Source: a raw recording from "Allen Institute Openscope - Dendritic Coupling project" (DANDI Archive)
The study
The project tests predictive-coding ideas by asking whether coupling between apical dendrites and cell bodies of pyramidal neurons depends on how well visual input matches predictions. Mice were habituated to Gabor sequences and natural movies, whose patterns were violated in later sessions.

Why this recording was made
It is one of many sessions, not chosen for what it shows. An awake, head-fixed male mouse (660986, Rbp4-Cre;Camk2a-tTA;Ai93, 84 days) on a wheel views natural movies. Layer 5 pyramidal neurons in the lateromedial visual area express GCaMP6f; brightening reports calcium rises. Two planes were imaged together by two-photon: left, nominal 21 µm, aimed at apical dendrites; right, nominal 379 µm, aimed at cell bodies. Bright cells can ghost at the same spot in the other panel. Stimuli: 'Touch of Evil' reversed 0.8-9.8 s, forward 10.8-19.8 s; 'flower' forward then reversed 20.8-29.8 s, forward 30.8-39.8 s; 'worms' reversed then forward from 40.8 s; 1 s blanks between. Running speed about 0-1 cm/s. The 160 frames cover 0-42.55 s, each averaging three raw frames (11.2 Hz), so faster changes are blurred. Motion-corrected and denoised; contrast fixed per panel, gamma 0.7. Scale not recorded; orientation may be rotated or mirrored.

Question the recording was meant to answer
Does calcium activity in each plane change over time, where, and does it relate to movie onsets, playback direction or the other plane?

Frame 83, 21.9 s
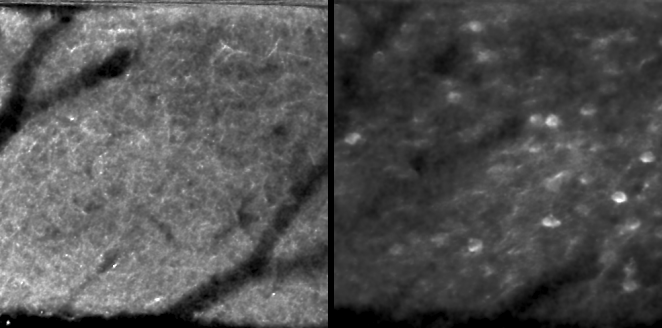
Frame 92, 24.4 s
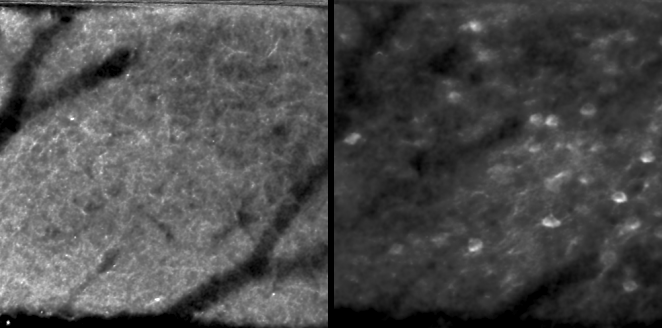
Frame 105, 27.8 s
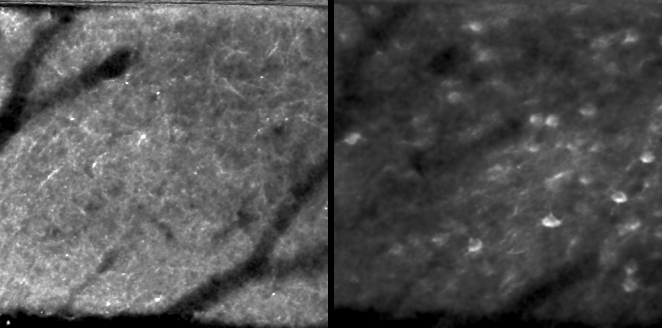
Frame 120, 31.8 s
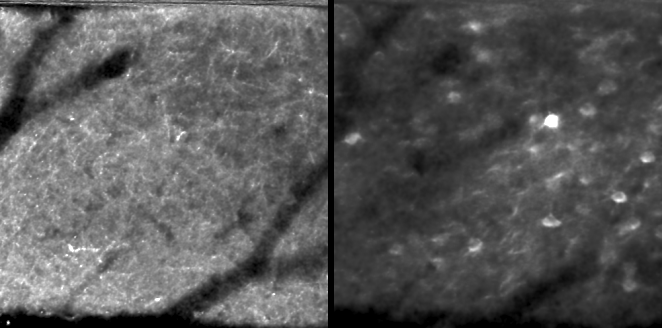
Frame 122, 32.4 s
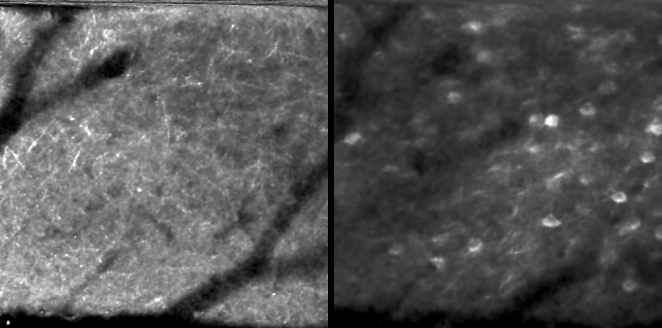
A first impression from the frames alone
Three somata rise 1-2 s into both forward 'flower' presentations, while the tuft pattern differs. Seen (frames and earlier notes): the same three structures rise 1.1-1.7 s after onset at 20.8 s and are rising again about 1 s after onset at 30.8 s. The pair member is much stronger the second time. The tuft branches active at these times are not the same. Inference: somatic output follows scene content or 'flower' onset more reliably than the sampled tuft does. Two trials cannot establish this, and the pair member also fires in the 30.5 s blank.

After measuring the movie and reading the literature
One deep cell marks the same movie start
In one mouse watching short films, a small layer 5 cell lit up 1 to 2 seconds into all four forward starts of a flower movie, on two days eight days apart, but only 2 of 81 followed cells were this consistent and one of the three cells first named was not.

The first reader saw three bodies in the soma plane brighten 1-2 s into both forward showings of 'flower'. The pixels confirm it, 2 of 2 showings, and windows holding events of all three occur only there. Motion is at most 0.2 pixel and no frame repeats. The pair member and small soma have weak echoes in the tuft panel, several times smaller than in the soma panel, so the somata are probably the source.

The three do not share one rule. The pair member also fires 0.4 s into forward 'Touch of Evil', which the reader missed, and in the blank at 30.5 s. The vessel body's largest event is at 28.1 s. Only the small soma is nearly confined to the flower starts.

Eight days later the same field was filmed with two more forward flower starts. The small soma fires 2.0 and 1.7 s after them and shows no other event: 4 of 4 starts over two days, 0 of 6 other movie starts, silence under blank and Gabors on day 79. The vessel body repeats weakly; the pair member is silent. Of 81 somata followed across days, 2 were active in all four starts at a similar delay, one of them with other events too; independent shifting of all 81 gave one such cell in at most 0.65% of runs. Population activity at flower starts correlates across days at 0.19-0.42, against at most 0.03 for flower with anything else, but this vanishes when three cells are dropped, and the comparable 'Touch of Evil' pair gave only 0.05.

Seen, then, is a repeated response in very few cells of one mouse. Its cause is untested: a scene moment, the start of forward flower, or eye movements locked to the film. Frame content, flip times and gaze were not available.

That somata follow the scene better than tufts is not established. The differences have intervals that include zero, on day 92 nine of ten repeating tuft sites agree in time, and no tuft was linked to its soma.

The movies are excerpts of 42 and 50 s from long sessions, denoised by the authors, three raw frames averaged, display clipped. Averaging and denoising can blur timing by a few tenths of a second and clipping hides peak size; neither should create a response at four separate starts. Excerpting limits the count to four.

I found no paper for this dandiset. The nearest opened, PMC8397750, already reports sparse movie episodes, stable in time and variable in gain, in V1 layer 2/3. New here is only a layer 5, lateromedial example with a reversed-start control. Aligning every flower showing in both full sessions would settle it.

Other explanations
1. Chance among sparse events. About 5% for the small soma after correcting for 81 cells (0.1-0.65% under independent shifts; shifts ignore shared arousal). More likely than not for the pair member as a flower cell.

2. Generic onset or arousal. About 10% for the small soma: 0 of 6 other movie starts, running near 0 in the main clip. Plausible for the pair member. Eye movements locked to the film remain open, with no data.

3. Start of forward flower rather than a scene moment. Open: latency varies from 1.0 to 2.0 s and frame content was not available.

4. Crosstalk, neuropil, motion. Under 5% for the small soma: the signal is much larger in the soma panel, and same-place r falls to 0.14 on day 92. On day 92 the vessel body's 15.8 s event follows its bright neighbour.

5. Somata more reliable than tufts (the reader's inference). Not established. Difference in population correlation 0.19 (95% CI -0.10 to 0.47) and 0.24 (-0.03 to 0.47); on day 92, 9 of 10 repeating tuft ROIs agree within 0.8 s against 5 of 9 somata. Tuft branches could not be registered across days (r 0.61, offsets disagree; flower-flower correlations -0.03 to 0.07). Tuft and soma of one cell were never linked.

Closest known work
Nearest: PMC8397750 (opened; Xia et al. 2021). V1 L2/3 neurons answer a repeated natural movie in sparse episodes, stable in time but unstable in gain over weeks. Same: sparse, time-locked, variable in size, across days. Left as new here: a layer 5 cell in LM, and a showing that begins reversed as a control; one mouse, 2 of 81 cells.

PMC8397766 (opened by keyword passages; Marks and Goard 2021): natural-movie responses drift over weeks, including in L5 of V1. Fits the pair member going silent; no tuft plane.

PMC10619982 (opened by keyword passages): movie-fields in 97% of LGN, V1 and AM-PM neurons. Same kind of selectivity, other areas and method.

PMC6974354 (opened by keyword passages; Francioni et al. 2019): L5 soma and tuft signals highly coupled, decreasing toward the tuft, coupling unchanged by visual stimulation.

PMC10860604 (opened) and PMC10192216 (abstract only): earlier somata-versus-apical-dendrite data; no passage on natural movies matched in the former.

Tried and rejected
- Soma-versus-tuft reliability, ghosts removed and bootstrapped: higher for somata both days, but both CIs include zero; timing agreement on day 92 favours tufts.
- Replay when the movie runs back: vessel body has late peaks at 7.3 and 7.4 s, but the population match between the two forward-then-reversed showings was 0.039, and c298 fired at 7.3 and 8.6 s. One late-window value, main forward-then-reversed against day-92 forward, was 0.29 and is unexplained.
- Cross-day tuft matching: no reliable registration.
- Motion and repeated frames: excluded. Crosstalk: present but small in the tuft panel.
- My first draft said there was no matching ghost; a check shows weak same-place signal in the tuft panel, and the text is corrected.

